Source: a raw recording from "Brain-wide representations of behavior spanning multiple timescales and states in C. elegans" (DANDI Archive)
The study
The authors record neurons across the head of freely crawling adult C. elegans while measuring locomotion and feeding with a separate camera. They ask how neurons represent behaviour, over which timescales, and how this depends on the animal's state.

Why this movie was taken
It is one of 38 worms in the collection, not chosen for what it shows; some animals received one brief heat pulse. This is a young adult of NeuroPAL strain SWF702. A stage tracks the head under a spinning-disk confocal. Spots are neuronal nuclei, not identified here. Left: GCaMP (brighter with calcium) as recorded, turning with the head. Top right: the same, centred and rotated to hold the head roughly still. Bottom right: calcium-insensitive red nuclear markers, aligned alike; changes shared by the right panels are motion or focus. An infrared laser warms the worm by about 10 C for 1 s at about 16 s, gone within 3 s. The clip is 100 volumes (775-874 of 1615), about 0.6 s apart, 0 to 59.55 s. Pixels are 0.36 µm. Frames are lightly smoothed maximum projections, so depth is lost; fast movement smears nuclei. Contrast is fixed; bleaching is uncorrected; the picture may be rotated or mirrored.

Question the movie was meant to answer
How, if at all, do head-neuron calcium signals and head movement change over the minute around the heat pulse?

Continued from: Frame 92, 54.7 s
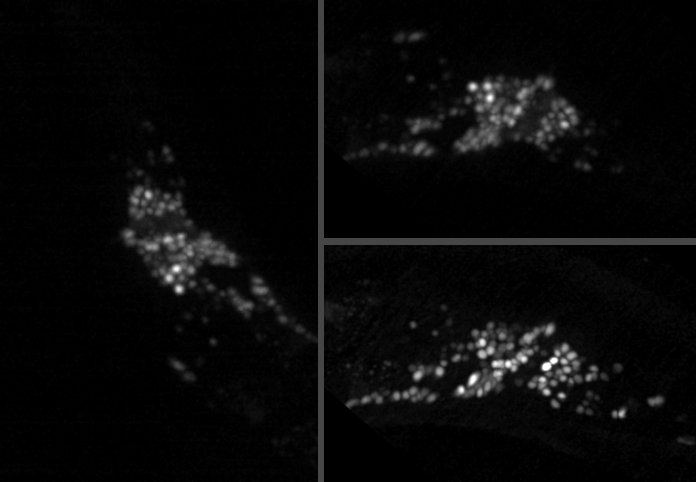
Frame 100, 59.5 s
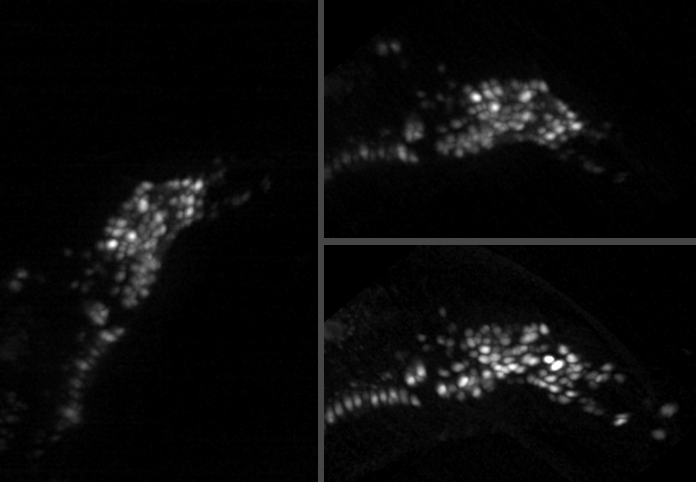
The worm crawls slowly forward, making two cordward bends separated by a brief straightening, while its rear-rim neurons stay active. The neck curls deeply by 56.5 s, with cord nuclei smeared sideways in both channels as that region sweeps fast. It is nearly straight by 57.7 s, then bends cordward again, nose first, by 58.9 to 59.5 s. If the cord is ventral, ventral neck muscles shorten, relax and shorten again; the nose-first order fits the forward crawling scored by the behaviour camera.

The rear-rim neurons stay brightest throughout without matching red dominance, and the one at the edge climbs to four times its earlier level, so its calcium probably keeps rising across the bends, again favouring a slower signal over bend coding. A few forward-ganglion neurons near the nose side also stand out by 59.5 s, perhaps with the new bend.

Over the minute, calcium changed in subsets rather than brain-wide. One group rose in the spontaneous reversal and again, for longer, in the reversal after the heat; another fell as backing began and returned with forward crawling. The heat probably triggered a reversal whose activity resembles a spontaneous one, but one pulse cannot show cause.

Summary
The worm's head ganglia turn sensory input into crawling commands through interneurons, while motor neurons bend the neck by contracting one side and relaxing the other. Before the heat, the worm crawls slowly forward and then reverses spontaneously (6.6 to 14.4 s by the behaviour camera): two rear main-cluster neurons dim as backing starts, and another three or four brighten from about 10 s. A fast movement blurs nuclei at 16.8 s, within about a second of the heat, and a second reversal runs from 17.5 to 27.1 s. The group that brightened in the first reversal stands out again from 18.0 s, and a rear pair opposite the cord becomes about nine times brighter between 22.3 and 24.1 s. The reversal ends in a deep bend away from the cord (27.1 to 27.7 s). In the forward run that follows, the reversal-linked group fades, the last of it at about 35 to 37 s, while forward-ganglion neurons and one rear neuron rise. A short reversal (44.5 to 47.5 s) ends in a cordward curl at 48.1 s, and rear-rim neurons brighten from about 52 s to the end.

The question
Largely answered for this one worm. The head jerks at 16.8 s, straightens by 17.4 s and the worm backs away for nearly 10 s, bending deeply toward the cord at 24.1 s and away at 27.7 s. Calcium changes in subsets, without a brain-wide surge in readable frames. The neurons that dominate this reversal also brightened in the spontaneous one, so most of the change tracks backing rather than heat itself; after the heat they stay bright for longer. Reversal is the usual response to such heat [PMC7100941], and two other heated worms began backing within about a second of the pulse while a third was already backing, but one pulse cannot prove cause here. Smearing at 16.8 s hides the immediate response, neurons are unidentified, and no pumping was scored at any time, so an effect on feeding cannot be judged.

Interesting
1. Two groups of main-cluster neurons oppose each other: one is active in both longer reversals and can outlast backing by about 9 s, the other is bright at 0 to 6.6 s and 37 to 44.5 s and falls as backing begins. They could be backward (AVA, AIB, RIM) and forward (AVB, RIB) command cells. Moderately confident of the pattern, not of identity. Test: identify them by NeuroPAL, align them with velocity over many pulses and sham times, then silence candidates.

2. Bend order follows direction: body before nose at 24.7 to 27.7 s, in a scored reversal, and nose first at 57.7 to 59.5 s, in forward crawling. The turn after the heat reversal goes away from the cord, that after the short reversal toward it. Moderate confidence in order, low for the turns. Test: compare bend-wave direction and turn side across all 38 worms.

3. A rear pair opposite the cord, nearly absent in red, is dim at 0 and 22.3 s, about nine times brighter at 24.1 s, and down to a third by about 30 s. Its calcium probably surged. A similarly placed cell brightens in another heated worm by 24.1 s, but such cells also brighten in two unheated worms, so heat is not required. Confident of the rise, not of its cause. Test: identify the pair and align it with bends, reversals and heat across animals.

